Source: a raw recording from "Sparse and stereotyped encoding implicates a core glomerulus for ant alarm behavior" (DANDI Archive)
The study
The authors use two-photon calcium imaging in living clonal raider ants (Ooceraea biroi) to ask how alarm pheromones are represented across the glomeruli of the antennal lobe, the brain's first smell centre, and how alike this is between individuals.

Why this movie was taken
It is one of many recordings, each with one 5 s stimulus (alarm pheromone, general odorant or control). This is a negative control: paraffin oil alone, 2.3 to 7.3 s by the caption (the archive says onset at 3 s). The ant is a female worker, 97-104 days into adulthood, with GCaMP6s in olfactory sensory neurons (ObirOrco-QF2, 15xQUAS-GCaMP6s; also ie1-DsRed). Right antennal lobe; up is lateral, right is anterior. Left panel: fluorescence, brighter as calcium rises, with dim planes boosted up to 5-fold. Right panel: largest dF/F among planes against the first two volumes, black 0% or less to white +150%; falls are not shown, and movement or depth drift can cause speckle, patches or bright edges. Each frame is a maximum projection of 8 of 33 planes, 15 µm apart (35-140 µm deep), so depth is lost. Sideways shifts were cancelled; bleaching was not corrected. 40 frames, about 1.2 s apart, 0-47.18 s; 0.385 µm per pixel.

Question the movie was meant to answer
Does fluorescence in the antennal lobe change around delivery of paraffin oil alone, and if so when and where?

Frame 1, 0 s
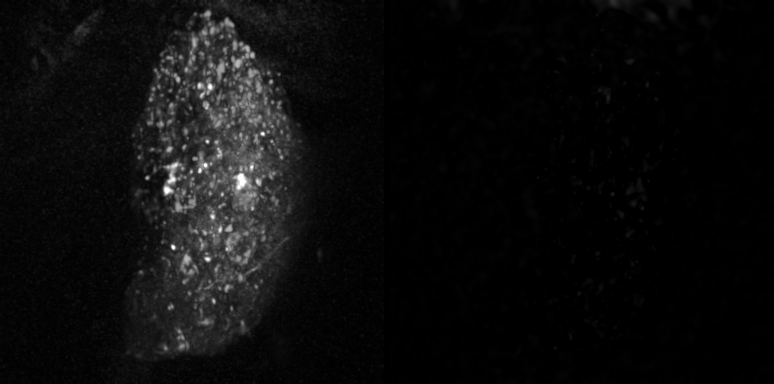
The antennal lobe here is seen through the axon endings of its olfactory sensory neurons, which run in from the antenna and sort by receptor type into glomeruli, about 500 of them in the ant lobe (PMC11265976). Odorant binding opens receptor-Orco channels in the antenna; the resulting spikes admit calcium at the axon terminals, where GCaMP6s brightens. Projection neurons and local interneurons receive this input but carry no sensor, so only the lobe's sensory input is reported. Paraffin oil, the odour solvent, tests whether delivery alone, through air movement or trace volatiles, excites these axons. A true response should fill whole glomeruli. In another recording of this ant, given 48% of the alarm pheromone 6-methyl-5-hepten-2-one, it began at about 7 s and outlasted the odour by tens of seconds.

Before delivery, most of the lobe is probably at rest. Sensor-bearing axons pack it from lateral tip to medial end, with resting fluorescence finely punctate laterally and more diffuse medially. The brightest clumps, mid-lobe and at its posterior edge, match in place and shape glomeruli that light up in that pheromone recording. There the posterior one was dimmer than the lobe average beforehand; here it is about 1.7 times the average. Calcium left over from earlier activity is therefore likelier than aggregate or autofluorescence, although I do not know the order of the recordings. The dF/F map is almost empty, as it must be because this volume is part of its own baseline. The faint flecks in mid-lobe are probably noise or slight movement.

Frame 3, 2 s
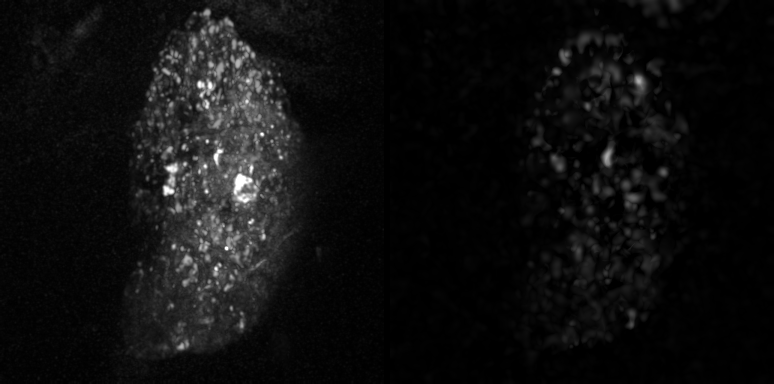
The brain has probably been shifting in depth since the start, bringing different parts of the axon terminals and glomeruli into the imaged planes; this mostly does not look like an odour response. The dF/F map fills from lateral tip to medial end, yet as small scattered blobs, arcs and edges rather than a few filled glomeruli. Its sudden filling is partly built in, because the 1 s volume belongs to its own baseline. The fluorescence layout changes about as much from 0 to 1 s as from 1 to 2 s, as fine medial puncta are replaced and the mid-lobe clump widens. Calcium entry would brighten terminals in place, not reshape this many structures at once.

One curved body beside the clump does brighten in place, by nearly half between 0 and 2 s, so a spontaneous calcium rise in a few axons is plausible there, although displacement could add to it. Timing argues against the oil for both: the changes are under way at 1 s, before delivery, and this volume falls around onset. Muscle contraction or haemolymph pumping could push the brain this way, though neither is visible.

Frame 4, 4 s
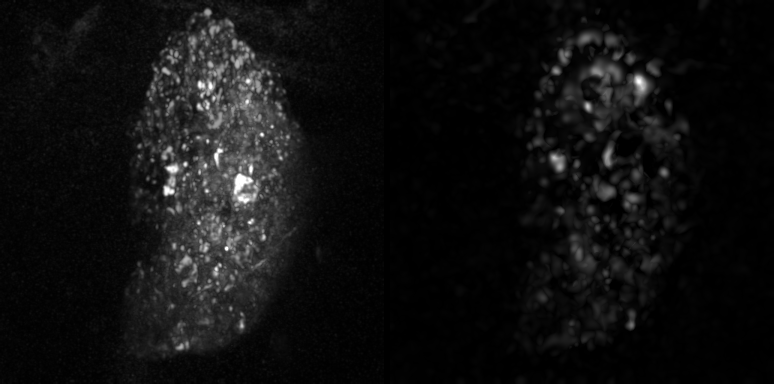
The axon terminals are still mostly showing displacement, now smaller and slower, while the oil stream is on. The raw fluorescence keeps the layout it took up at 2 s: the bright mid-lobe clump and the curved body beside it stay put, and most puncta persist. In the dF/F map, nearly the same spots and arcs have strengthened rather than a new set appearing. Arcs near the lateral tip still lie against dark gaps, as expected when structures of uneven brightness move in depth. The curved body has instead stopped brightening, as it would just past the peak of a brief calcium rise.

A few compact patches rose more clearly: one on the anterior side near the lateral tip, one toward the posterior edge, and a rounded one just medial to the curved body. The first two were already present around onset, which argues against the oil having started them. The rounded patch is the better candidate for calcium entry into one glomerulus, but further drift could equally produce it. Persistence alone will not decide, because this ant's pheromone responses also outlast delivery; a reversal that brings back an earlier layout would point to displacement.

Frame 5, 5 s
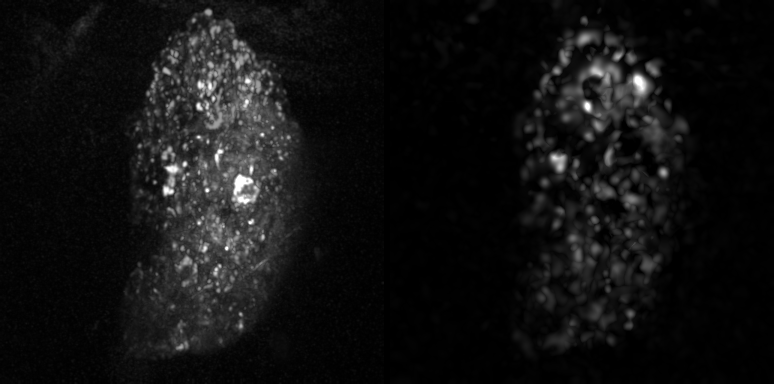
The sensory terminals are still being displaced while the oil stream continues, and no glomerulus shows a clear odour response. The patch near the lateral tip on the anterior side and a small spot beside the dark gap there keep rising, while the curved body dims slightly. In the fluorescence, a curved band of terminals has become visible between the lateral cluster and mid-lobe, and more small flecks appear medially, as expected if further depth movement brings new structures into the imaged planes. In another recording of this ant, given 6-methyl-5-hepten-2-one, a similar pattern of arcs with the same anterior patch appears from 2 to 6 s, before any odour glomerulus responds. The pattern is therefore not peculiar to the oil, though air switching or movement common to both trials could cause it.

The rounded patch holds its strength but its outline breaks up as its surroundings brighten, so it remains ambiguous. The anterior patch has kept its place and risen steadily, so a slow calcium rise there remains possible, but its neighbours' arcs and gaps make continuing drift more likely.

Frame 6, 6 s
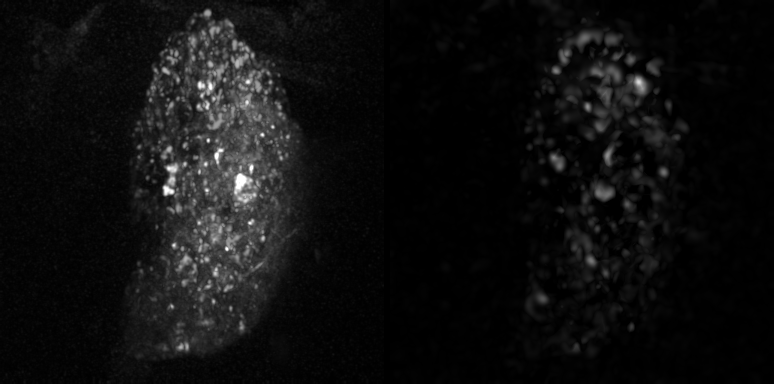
The brain has probably moved partway back toward its baseline depth, so the sensory terminals again resemble their earlier state while the oil stream is still on. Patches across the whole lobe dim together, and the medial half of the dF/F map loses most of its blobs. In the fluorescence, the mid-lobe clump becomes compact again. Continued odour drive should have held a response up until delivery ended, although adaptation could weaken one; it would not explain the clump's change of shape.

The anterior patch near the lateral tip has stopped rising and dimmed with its neighbours, which weakens the slow calcium rise I left open there. The curved body keeps its fluorescence through the change of layout, as slowly decaying calcium would. The rounded patch medial to it also keeps about its 4-5 s strength, now smooth and compact, but its brightest point has moved a few micrometres. A neighbouring structure entering the imaged planes could explain that, as could local calcium.

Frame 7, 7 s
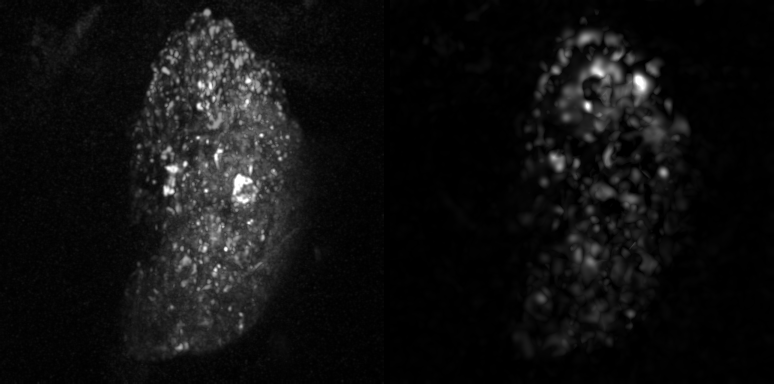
The brain has probably swung back in depth, returning the sensory terminals close to their 5 s arrangement as the oil stream nears its end. In the fluorescence, the mid-lobe clump widens again and the curved band between it and the lateral cluster reappears. Around the lateral dark gap, the arcs, the small spot on its edge and the anterior patch brighten together, while the rounded patch medial to the curved body flattens and breaks up as it did at 5 s.

My 6 s reading of a return toward baseline depth now looks like one phase of a back-and-forth movement. Such reversals within one or two volumes are hard to reconcile with slow GCaMP6s decay, but could come from muscle contraction or haemolymph pumping, which the movie does not show directly. The anterior patch's rebound could still include some calcium, as could a faint, smoother brightening along the anterior side just medial to it, but neither stands apart from the shared movement.

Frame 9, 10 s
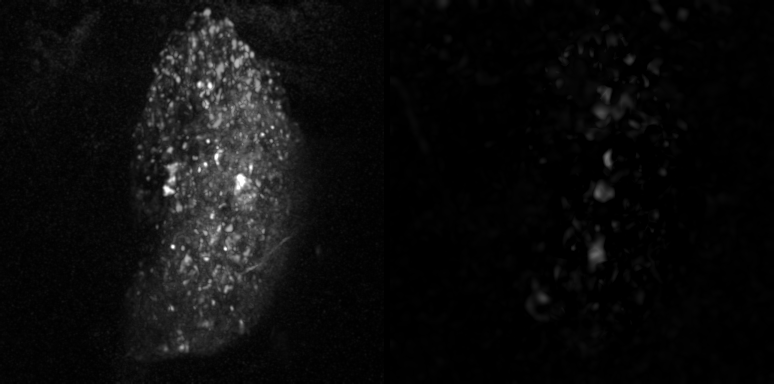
The brain has probably slid back close to its baseline depth, so the sensory terminals again lie much as they did before delivery. The lobe barely changes at 8 s, apart from slight dimming, then between 8 and 10 s nearly all the dF/F patches collapse together, including the anterior patch and the arcs around the lateral dark gap. In the fluorescence, the mid-lobe clump becomes compact and the curved band lateral to it disappears. This fall follows the end of delivery, but simultaneous loss in about one volume with a changed layout fits displacement better than GCaMP6s decay. The two bright clumps, which lie at pheromone-sensitive glomeruli, dim too, although this ant's pheromone response was building at this stage in another recording.

A few structures escape the collapse. The curved body keeps its fluorescence, which supports a real calcium rise that began before the oil. The rounded patch weakens only modestly. Farther medially, a patch brightens as its surroundings go dark, so local calcium is plausible there, although its start after the shift to a new depth leaves sampling possible. A faint ring also remains near the medial end.

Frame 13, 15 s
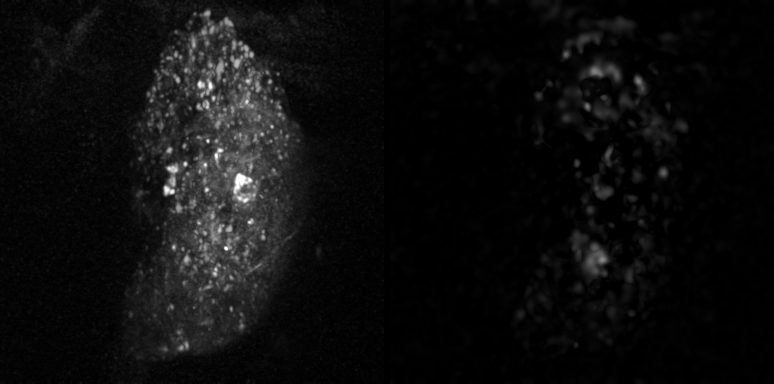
The brain probably settles near its baseline depth and then moves again, well after the oil stream has ended. From 10 to 12 s the dF/F map empties almost completely, apart from the rounded patch, the curved body lateral to it and the patch farther medially. At 13 s scattered patches return through the lateral half. By 15 s arcs ring the lateral dark gap, the mid-lobe clump has widened, and the rounded patch has broken up, much as at 5 and 7 s. This recurrence about 6 s after delivery argues against airflow as its cause; the ant's own muscle or haemolymph activity is likelier, though unseen.

The medial patch is the best local calcium candidate so far. Its fluorescence peaks near 11 s, above its pre-oil level although the lobe lies at a similar depth, and is still raised at 15 s after the layout changes again. It begins about 7 s after oil onset, so a weak delayed response cannot be excluded on timing. It is a single small patch, away from the glomeruli that answered alarm pheromone in this ant, and could equally be spontaneous. The curved body dims only slowly through both layouts, again as calcium would.

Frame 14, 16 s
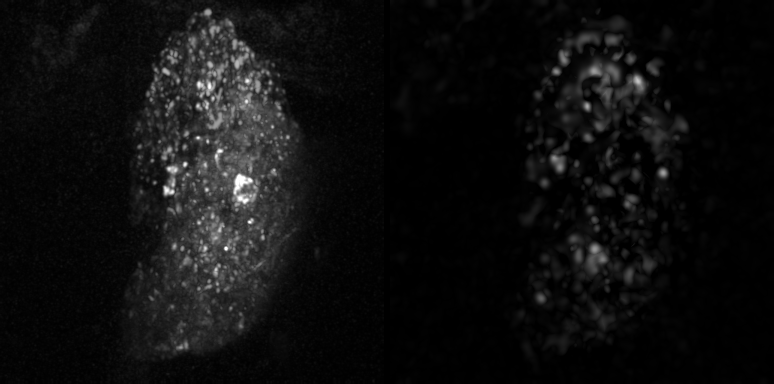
The brain is probably displaced further in depth, bringing more sensory terminals into the imaged planes about 9 s after the oil stream stopped. Within one volume the chain of small spots around the lateral tip fills out and extends along the posterior edge, a paired patch appears on the posterior side of mid-lobe, and more flecks appear medially. In the fluorescence, the curved band of terminals between the lateral cluster and mid-lobe reappears, as at 5 and 7 s, while a fine bright line near the anterior medial edge fades.

Spots strung along the lobe's curved border fit a depth shift sampling a different cross-section better than many glomeruli firing together. The anterior patch brightens too, but the arcs around the lateral dark gap persist beside it, so calcium cannot be separated out. The medial patch now mixes with smaller spots, as displacement would cause, yet it is about as strong as at 15 s, so the local calcium I suggested there remains possible.

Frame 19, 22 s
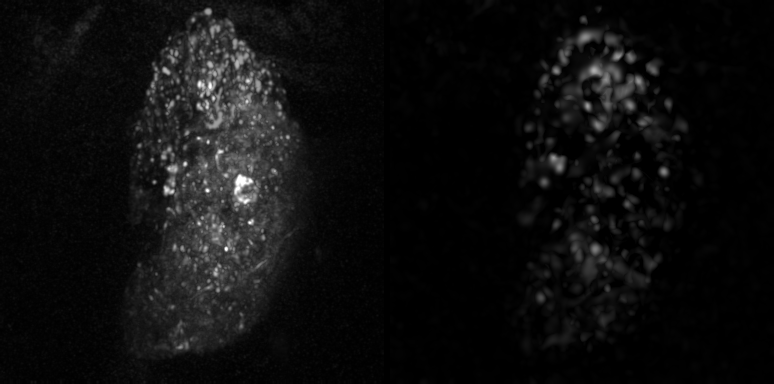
The brain has probably settled at a displaced depth, so the sensory terminals hold nearly the arrangement reached at 16 s, now almost 15 s after the oil stream stopped. In the fluorescence, the widened mid-lobe clump and the curved band lateral to it stay put. In the dF/F map, the chain of spots around the lateral tip, the arcs around the dark gap and the paired posterior patch persist with only small fluctuations. Evoked calcium in this ant can last this long, so the plateau's duration alone does not decide; its close match to the layout seen before favours displacement.

Within this steady layout, two structures fade. The posterior-edge clump loses about an eighth of its fluorescence from 16 to 22 s, while the lobe as a whole loses only a few percent, and the curved body falls by a similar share. Both fit slowly decaying calcium, probably left from activity before the oil; the dF/F map cannot show the clump's fall. The medial patch has also dimmed by 22 s, as a local transient would, with small flecks around it. No whole glomerulus fills, so no delayed response to the oil is evident.

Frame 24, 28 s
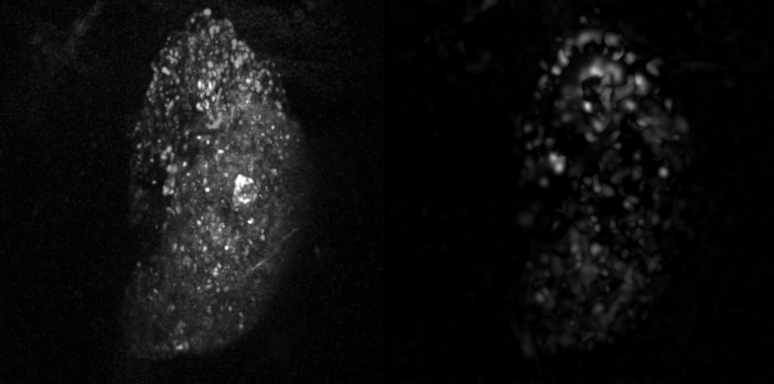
The brain probably still rests at its displaced depth, with a small, brief excursion, so the sensory terminals keep nearly the arrangement they have held since 16 s. At 23 s the arcs around the lateral dark gap, the spot on its edge, the anterior patch and the smooth anterior area brighten together. They subside by 25 s, then partly recover by 27-28 s, while the widened mid-lobe clump and the paired posterior patch stay in place. The posterior-edge clump meanwhile keeps fading without following the excursion, so calcium is probably still leaving those terminals.

The rise and fall of the lateral signals is quick but not too quick for a GCaMP6s transient, so a small spontaneous calcium rise remains possible. Shared displacement is likelier, because a faint streak outside the lobe, probably not sensory terminals, also appears in the dF/F map at 24 s and again later. Medially, a round spot dims and the rest becomes more diffuse, consistent with slow drift or decaying local calcium. Coming about 16 s after the oil stopped, none of this looks like a response to it.

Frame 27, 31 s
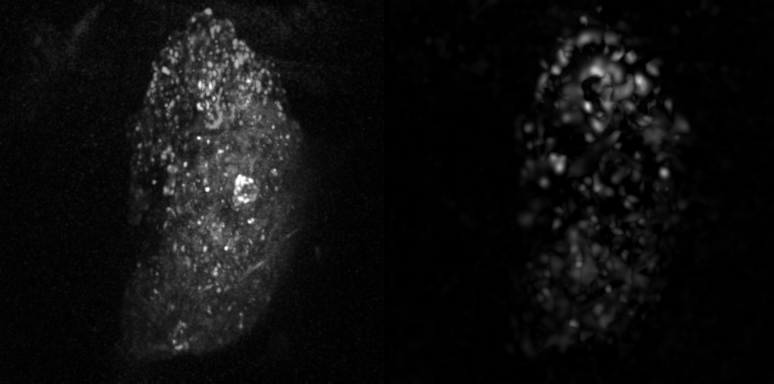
The brain probably still rests at its displaced depth, with one small excursion and continued slow drift, so the sensory terminals largely keep the arrangement held since 16 s. At 29 s the rim of the lateral dark gap, the spot on its edge and the anterior patch brighten together, then fall back by 30 s, repeating the shared flicker of 23-25 s. The paired posterior patch and the lateral chain of spots stay in place. Against this steady layout the posterior-edge clump continues its fade, now down by more than a third since the start.

Two faint structures emerge more gradually: a smooth oblique band medial to the gap by 30 s, and a thin ring lateral to the mid-lobe clump at 31 s. The ring brightens at its edge rather than filling, as expected if a rounded structure, possibly a glomerulus, shifts slightly in depth. The smooth anterior area also remains modestly raised, so weak local calcium there is not excluded. More than 20 s after the oil stopped, nothing suggests a delayed response.

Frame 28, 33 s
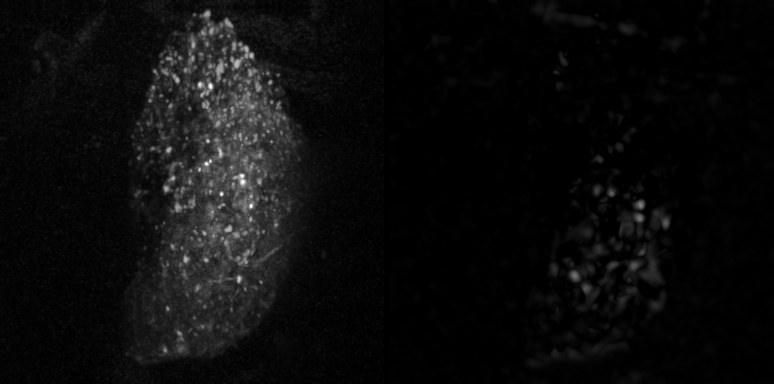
The brain has probably jumped in depth again, ending the displaced state held since 16 s and giving the sensory terminals a different arrangement within about one volume. Across the lateral half, the arcs around the dark gap, the anterior patch, the chain of spots and the paired posterior patch nearly all vanish together. In the fluorescence, the widened mid-lobe clump is reduced to a few small bright spots and the curved band disappears. Such a loss is too fast and too widespread for typical GCaMP6s decay, which weakens tonic firing as an explanation of the plateau. The smooth anterior area disappears as well, leaving little support for weak local calcium there.

The fluorescence layout now most resembles that of 10-12 s rather than 0 s, and new small spots and smoother patches appear from mid-lobe medially, suggesting overshoot past baseline or tilt. With the depth nearly matched, the posterior-edge clump is still over a third dimmer than at 10-12 s, while most of the lobe differs by only a few percent. Its fade is therefore probably real calcium decay, not displacement. Local calcium medially cannot be excluded, but about 25 s after the oil stopped, a delayed response is unlikely.

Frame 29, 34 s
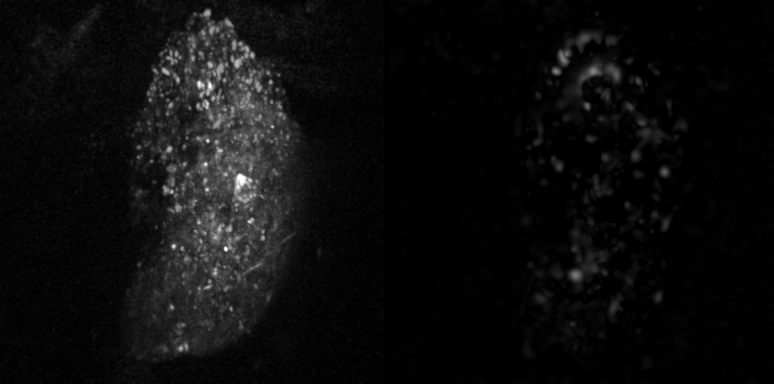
The brain has probably swung back toward the displaced depth within about one volume, so the 33 s jump was a brief excursion rather than a lasting end to the plateau, as I had put it. The arcs around the lateral dark gap, the spot on its edge and the chain of spots around the lateral tip all return together, and in the fluorescence the few small mid-lobe spots are replaced by one broad, bright clump. The paired spots and smoother patches that appeared in the anterior mid-lobe at 33 s vanish, as do the streaks outside the lateral tip and along the medial border.

That exchange also weakens local calcium as the source of the 33 s medial patches, since GCaMP6s would usually decay more slowly. The return is incomplete: the lateral signals are modest and scattered spots remain medially. A smooth halo beyond the gap could include some calcium, but it accompanies the shared shift. About 27 s after the oil stopped, no odour response is evident.

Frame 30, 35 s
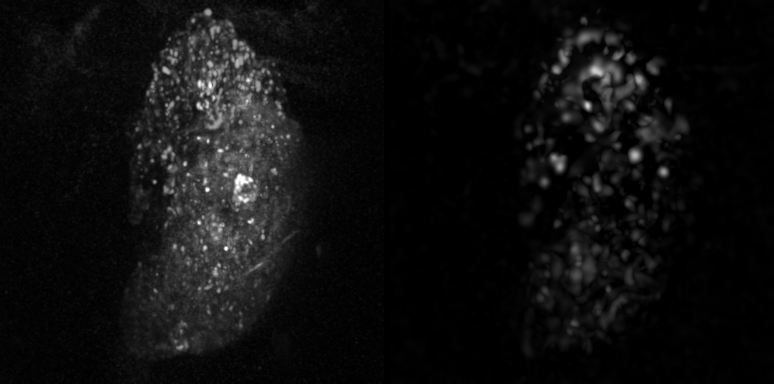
The brain has probably moved further back toward its displaced depth, so the sensory terminals again resemble their 16-31 s arrangement, about 28 s after the oil stream stopped. The arcs around the lateral dark gap, the spot on its edge, the chain of spots around the lateral tip and the paired posterior patch all strengthen within one volume. In the fluorescence, the curved band between the lateral cluster and mid-lobe reappears, and the mid-lobe clump becomes rounder and breaks into several bright pieces. This completes much of the return I called incomplete at 34 s.

Of two round spots in the anterior mid-lobe, the companion nearer the anterior edge returns to its earlier level with the layout. The more lateral one goes far beyond the level it held in this arrangement from 16 to 31 s, so the depth shift does not account for it. A local calcium rise in a few axons, probably spontaneous, is likelier, though a small structure entering focus is possible. Medially, a compact spot gives way to diffuse patches and small curved edges, again suggesting resampling rather than whole glomeruli filling.

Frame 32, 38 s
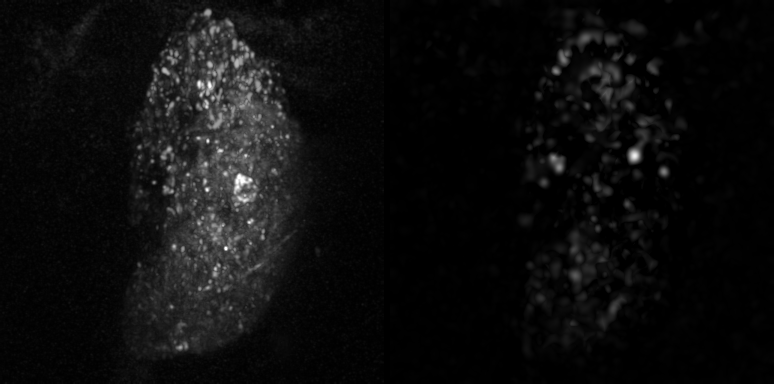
The brain has probably shifted partway in depth again, with most of the change between 36 and 38 s, about 30 s after the oil stopped. The arcs around the lateral dark gap dim together, the spot on its edge is nearly lost, and the smooth anterior area shrinks to a short tail. In the fluorescence, the curved band of terminals fades while the mid-lobe clump keeps its broad form, so this is no full reversal like the 33 s jump.

The more lateral of the two round anterior spots behaves differently: it keeps brightening to 38 s as its neighbours fall. Its fluorescence had stayed nearly flat through every earlier layout and is now about a fifth higher, which favours a local spontaneous calcium rise in a few axons over displacement. A small structure entering focus is still possible, and its companion dims slightly with the rest. Such a late, isolated spot gives no evidence of an oil response.

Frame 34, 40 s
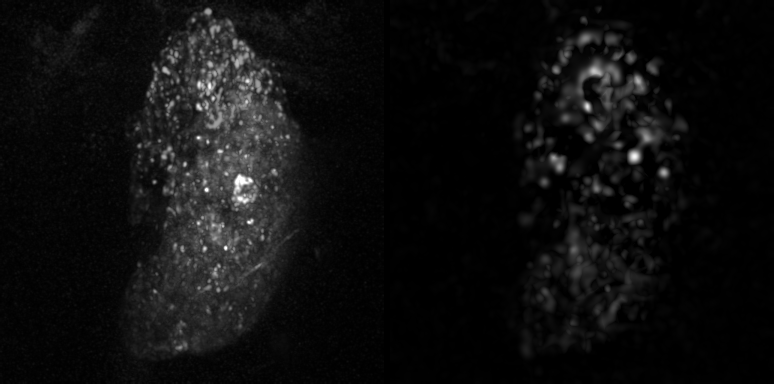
The brain has probably slid back toward its displaced depth over two volumes, making the partial shift at 38 s another excursion. At 39 s the arcs around the lateral dark gap and the spot on its edge brighten, and by 40 s they are stronger still, with sharper contrast against the gap. In the fluorescence, the curved band of sensory terminals becomes clearer again. The smooth anterior area also regrows from its short tail, and medially faint streaks and small curved edges spread without any glomerulus filling. Bright rims returning with the same layout fit displacement better than renewed firing.

The more lateral round anterior spot stays near its highest level through both the dimming and this recovery. The paired posterior patch also stays nearly steady, but that patch came and went with the larger jumps, whereas this spot was inconspicuous in all earlier layouts. Sustained local calcium remains the better reading, and about 33 s after the oil stopped it would not indicate an oil response.

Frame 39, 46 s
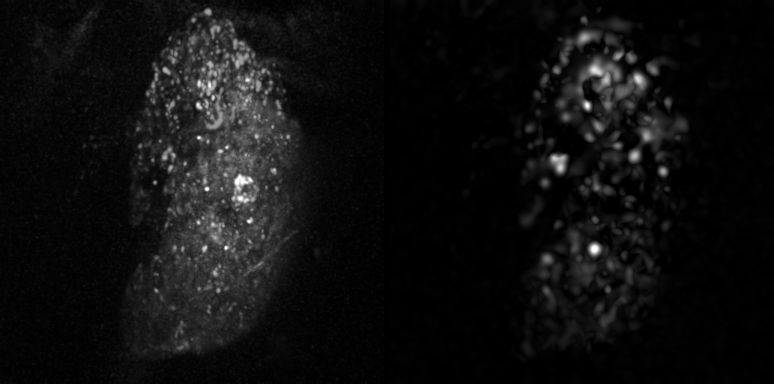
The brain probably remains near its displaced depth with slow drift, so most sensory terminals keep their arrangement while a few spots change independently. The arcs around the lateral dark gap and the spot on its edge soften slightly by 42 s, then strengthen to 45-46 s with the paired posterior patch. The mid-lobe clump and curved band hold their form in the fluorescence, so this is no jump like that at 33 s. The posterior-edge clump has by now lost about half of its starting fluorescence.

The more lateral round anterior spot fades gradually from 44 s while those neighbours rise. A rise from 34 s, a plateau of several seconds and a slow fall, against the trend of its surroundings, fit a local calcium transient better than drift. Medially, a compact spot brightens abruptly at 45 s and becomes the brightest in the dF/F map by 46 s. A spontaneous calcium rise is possible there, but its site was equally bright in the fluorescence at earlier times, including 5 and 21 s, and changed with depth, so re-entry into focus is at least as likely. Starting more than 35 s after the oil stopped, it is unlikely to be an oil response.

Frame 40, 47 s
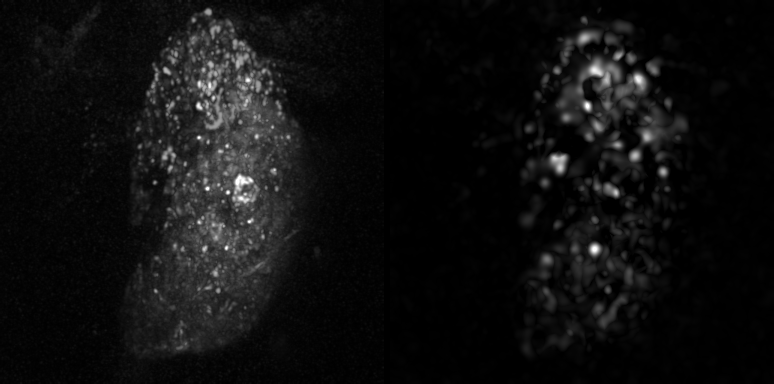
The sensory terminals mostly hold their displaced arrangement in this last volume, about 40 s after the oil stopped, with the arcs around the lateral dark gap and the paired posterior patch nearly unchanged. The main change is a short, elongated patch beside the mid-lobe clump, on its posterior side, which brightens from a faint spot within one volume. Local calcium entry is possible, but a small depth shift is at least as likely: the fine oblique line near the anterior medial edge breaks up and faint streaks outside the lobe strengthen at the same time. With no later volume, its decay cannot be checked. The compact medial spot stays bright, which still fits either spontaneous calcium or a structure remaining in focus.

Over the whole movie, most dF/F changes began around or before oil onset, reversed repeatedly and recurred long afterward, as displacement would. Beneath them the posterior-edge clump, at a pheromone-sensitive glomerulus, lost about half its fluorescence, probably as calcium from earlier activity decayed. I see no clear glomerular response to paraffin oil, although a weak one hidden by the movement cannot be excluded.

